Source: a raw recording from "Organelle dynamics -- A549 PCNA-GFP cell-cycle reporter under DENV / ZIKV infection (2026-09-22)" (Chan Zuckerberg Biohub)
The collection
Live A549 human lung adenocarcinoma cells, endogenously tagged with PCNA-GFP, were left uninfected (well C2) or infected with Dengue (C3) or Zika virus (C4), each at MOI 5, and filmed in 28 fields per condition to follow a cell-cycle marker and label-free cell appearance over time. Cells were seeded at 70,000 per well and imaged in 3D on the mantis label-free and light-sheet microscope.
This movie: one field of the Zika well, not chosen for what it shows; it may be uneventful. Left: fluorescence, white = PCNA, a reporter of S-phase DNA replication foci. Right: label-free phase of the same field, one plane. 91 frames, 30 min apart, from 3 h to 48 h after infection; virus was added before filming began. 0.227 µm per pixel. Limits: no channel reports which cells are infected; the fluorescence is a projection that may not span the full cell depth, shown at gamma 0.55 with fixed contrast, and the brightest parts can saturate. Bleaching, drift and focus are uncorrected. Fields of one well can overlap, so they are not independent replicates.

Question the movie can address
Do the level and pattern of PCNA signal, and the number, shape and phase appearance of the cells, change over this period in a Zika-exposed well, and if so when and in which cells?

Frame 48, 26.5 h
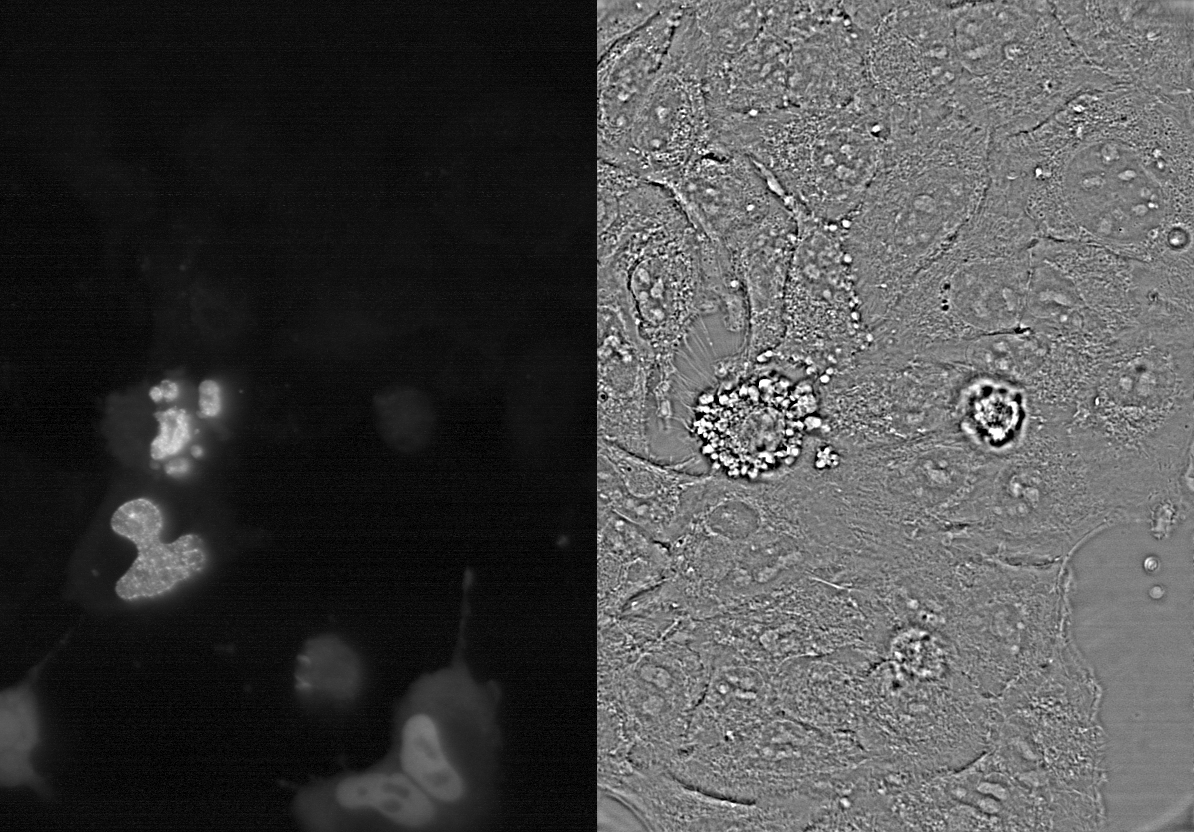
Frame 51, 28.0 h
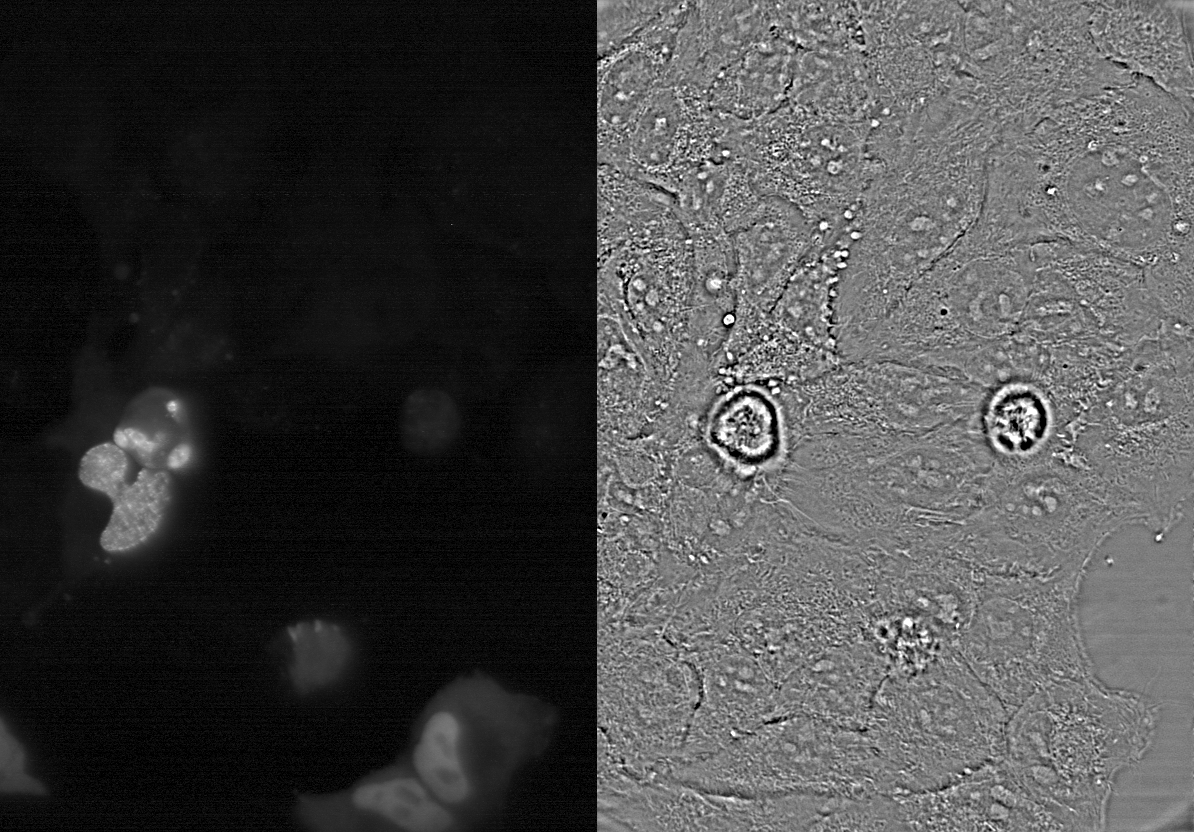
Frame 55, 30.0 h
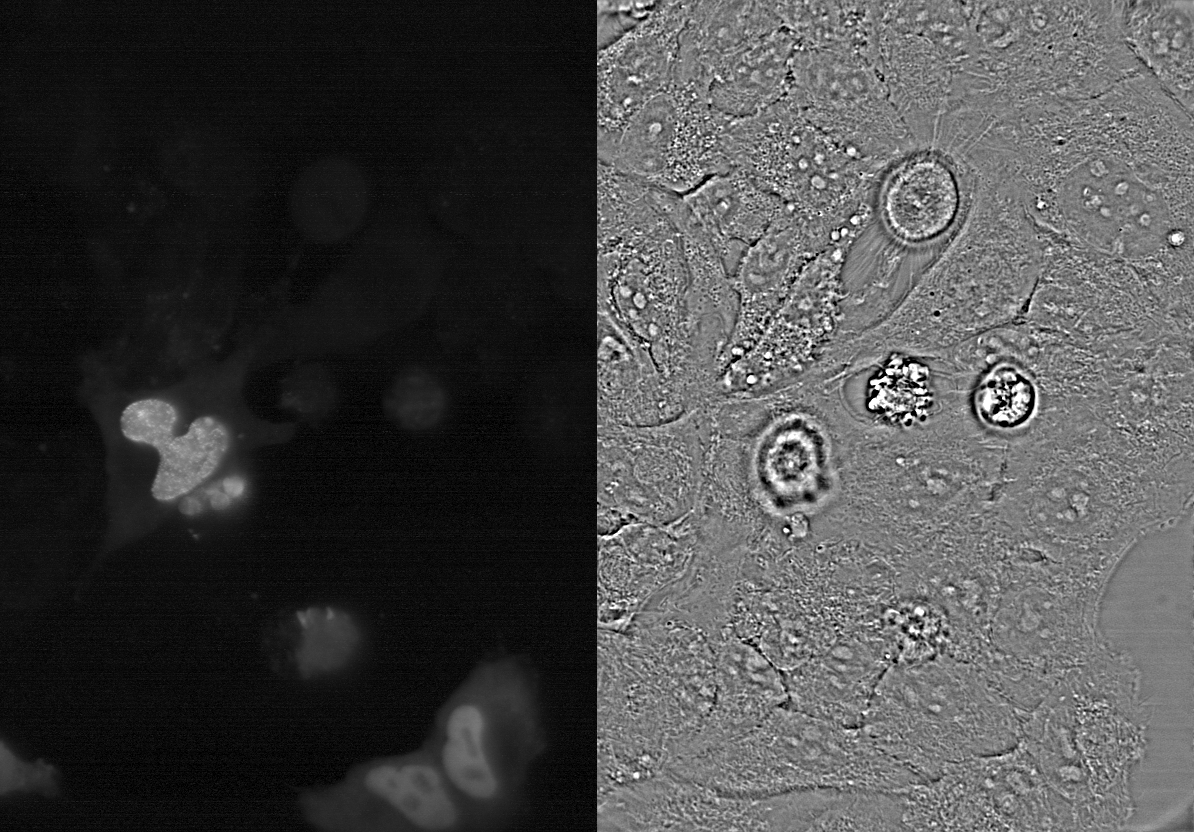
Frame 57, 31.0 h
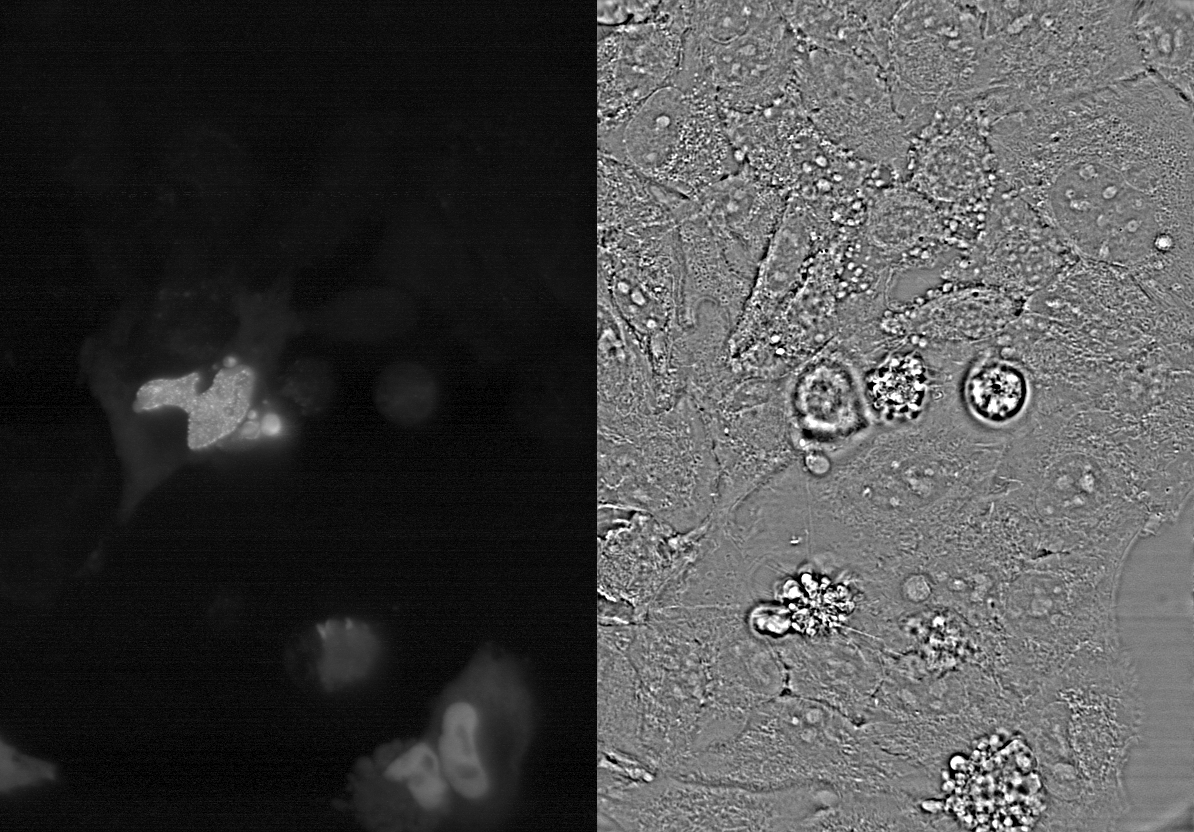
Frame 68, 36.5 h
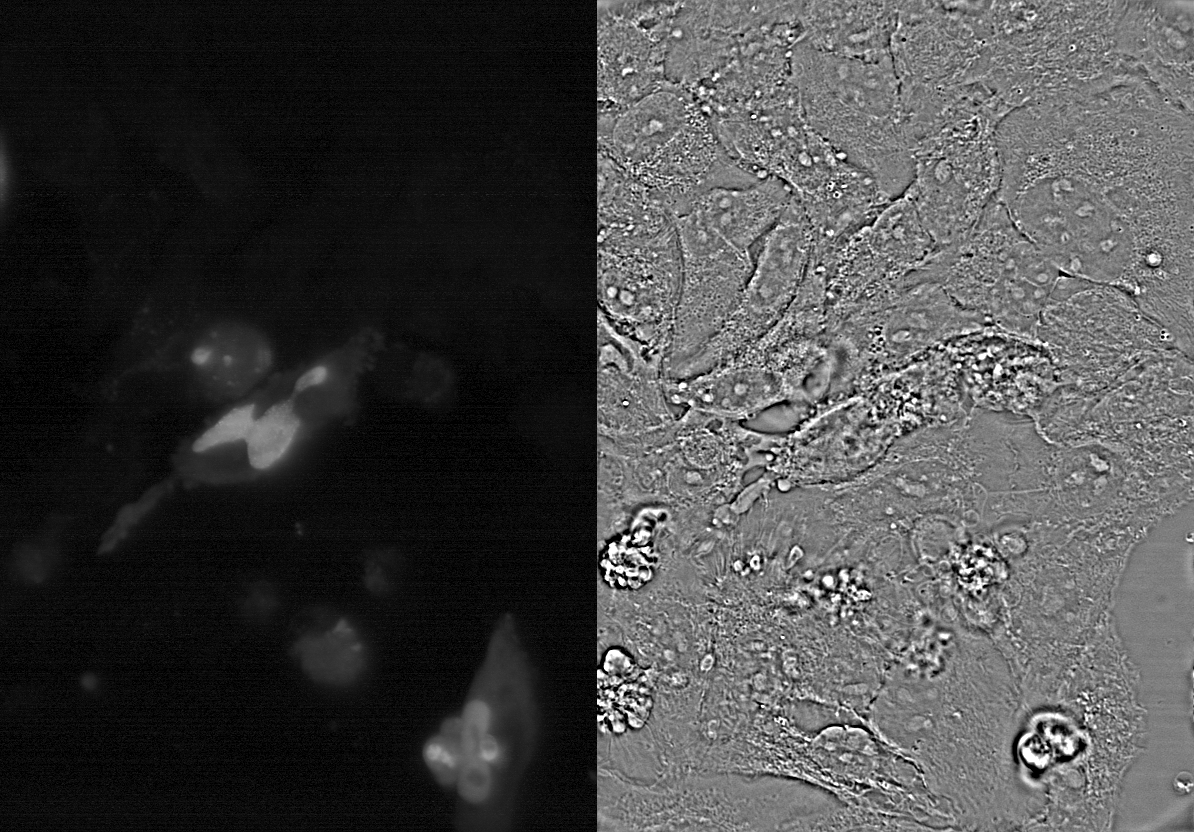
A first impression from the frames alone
PCNA reappears in the cytoplasm as replication foci fade, unlike the normal S-to-G2 exit in the same field. At 12-26 h this cell's cytoplasm is nearly dark and PCNA is nuclear. From about 31 h the cell outline becomes visible, and by 32.5-36 h it is clear, over the same interval in which the foci fade to a smooth nucleus. The earlier cell that finished S normally (6.5 h) had a uniformly bright nucleus with almost dark cytoplasm. The two smooth nuclear patterns therefore differ in compartment. Inference: the second may reflect nuclear envelope leakage, reduced import or clamp unloading in a failing cell, not G2. A thicker, narrowing cell would also raise cytoplasmic signal in a projection. This could separate the two readings the notes left open.

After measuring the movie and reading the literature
Replication protein enters cytoplasm hours before cell dies
In one of four replicating cells that we saw die in Zika-exposed culture, a DNA-replication protein gradually brightened outside the nucleus over several hours as its replication spots faded; the cause, and any link to the virus, is untested.

What is missing comes first. The files carry no thickness, import, envelope or infection measurement, and I did not examine dying uninfected cells. So the mechanism and any link to Zika are untested.

PCNA normally spreads through the cell at mitosis, concentrates in the nucleus in G1, forms foci in S phase, and turns uniformly nuclear at the end of S until the envelope breaks down. The mother cell does this by eye, as do 3 of 3 uninfected exits followed to mitosis. Published endogenous PCNA follows the same rules.

The surviving daughter differs. It enters S at about 13.5 h, its cytoplasm reaches a trough at 17-20 h, and the signal climbs from about 20-23 h, earlier than first reported. The ring is 13-15 units at 24.5-27.5 h and 36 at 35.5 h, while the nucleus brightens about 1.2-fold; the nuclear-to-cytoplasmic ratio falls from 20 to 8.6 and foci contrast halves without a coarse late-S stage. It fragments by 38.5 h without dividing. The observation is real in this cell, and it is not an ordinary S-to-G2 exit.

The cause is open. The image is a projection of unstated type, and rounding alone brightens dim cells about threefold, so shape could produce some or all of the rise. Against that, between 25.5 and 32.5 h the outlined footprint hardly changed while its cytoplasmic sum doubled. But the sum depends on the outline: a looser mask that merged neighbours showed no rise, and the footprint shrinks about 40% from its 20 h size. The nuclear sum did not fall while the cytoplasm first doubled, which weakens simple leakage and allows new or unimported protein. The ratio at 35 h resembles the cell's own G1 value, so the nucleus still concentrates PCNA. Lost retention is my leading reading at only about 45%.

It generalises poorly: 1 of 4 dying replicating cells is clear. The sister is weaker (12 to 23). Two cells in another Zika field died with dark cytoplasm by eye, one after its foci faded, although the automated ring of one rose from 5 to 12. Another Zika-well cell brightened in the hour before division. Automated rings in crowded uninfected cells also rose, from 6 to 15 and 25, so a modest control rise is not excluded.

Nuclear proteins moving to the cytosol early in apoptosis are known, Zika alters nucleoporins, and SARS-CoV-2 moves PCNA to the cytoplasm. What remains is one live PCNA example.

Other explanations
Thickness/projection (about 32%): the display is a projection of unstated type that may not span the cell. It could produce part or all of the rise, especially if it under-samples thin lamellae. FOR: GFP-dim cells rounding up brighten about threefold locally (4 -> 13); footprint shrinks about 40% from the 20 h outline and 23% from 25.5 h. AGAINST: footprint nearly unchanged 25.5-32.5 h while the signal doubled; nucleus brightens only 1.15-1.2x.
More PCNA made, or freed from DNA and not imported (about 14%). FOR: nuclear sum holds while cytoplasm rises, total up 9% at 32.5 h. AGAINST as sole cause: normal exits free the pool yet stay mainly nuclear.
Late G2/prophase (about 4%). FOR: one C4_0061 cell brightened for an hour before division. AGAINST: here over 10 h and no mitosis.
Debris or overlap from the dead sister (about 5%). FOR: debris overlies the cell at 28-31.5 h, and the ring steps up as it separates (20.5 to 26 at 31.5-32 h). AGAINST: rise starts before the sister dies, is diffuse, and continues after debris separates.

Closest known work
Nearest: PMC7184752 (opened, passages), review: in apoptotic stress, nuclear proteins (nucleophosmin, nucleolin, histone H1) move to the cytosol before late apoptotic events. Same kind of event; what is left as new is only a live PCNA example in a Zika-exposed culture, n = 1 clear cell.
PMC5464964 (opened, passages): endogenous mRuby-PCNA; granularity peaks at end of S, then uniform; enters cytoplasm at nuclear envelope breakdown. Same normal rules; no infection.
PMC9168989 (opened, passages): SARS-CoV-2 infection or M protein moves PCNA to the cytoplasm; different virus, immunofluorescence and fractionation rather than live single-cell filming.
PMC7354628 (opened, passages): Zika alters TPR, Nup153, Nup98, studied in Huh7; possible mechanism; no PCNA passage returned.
PMC3501000, PMC5069676, PMC7377826 (abstracts only): cytoplasmic PCNA in neutrophils, leukaemia, osteoclasts.

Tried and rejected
Low-threshold whole-cell mask merged sister and neighbours and gave no rise in summed cytoplasm; replaced by a half-level mask, a choice made after seeing the first, so the summed signal is less secure than the ring. Automatic S-exit detector did not flag the target and gave rises in C2_0003 of 6 -> 15, 12 -> 21 and 6 -> 25; other uninfected exits were near flat (8 -> 10-12 in C2_0030; 7 -> 6-9 in C2_0080) or 17 -> 23-24. By eye the C2_0003 rings lie in crowded, overlapping cells and cytoplasm is only faintly brighter, but a modest control rise is not excluded. The tracker lost the mother cell (3-7 h) and the C2_0080 examples, so their dark cytoplasm is by eye. The C4_0149 series in a check locked on an unintended nucleus and is not used.

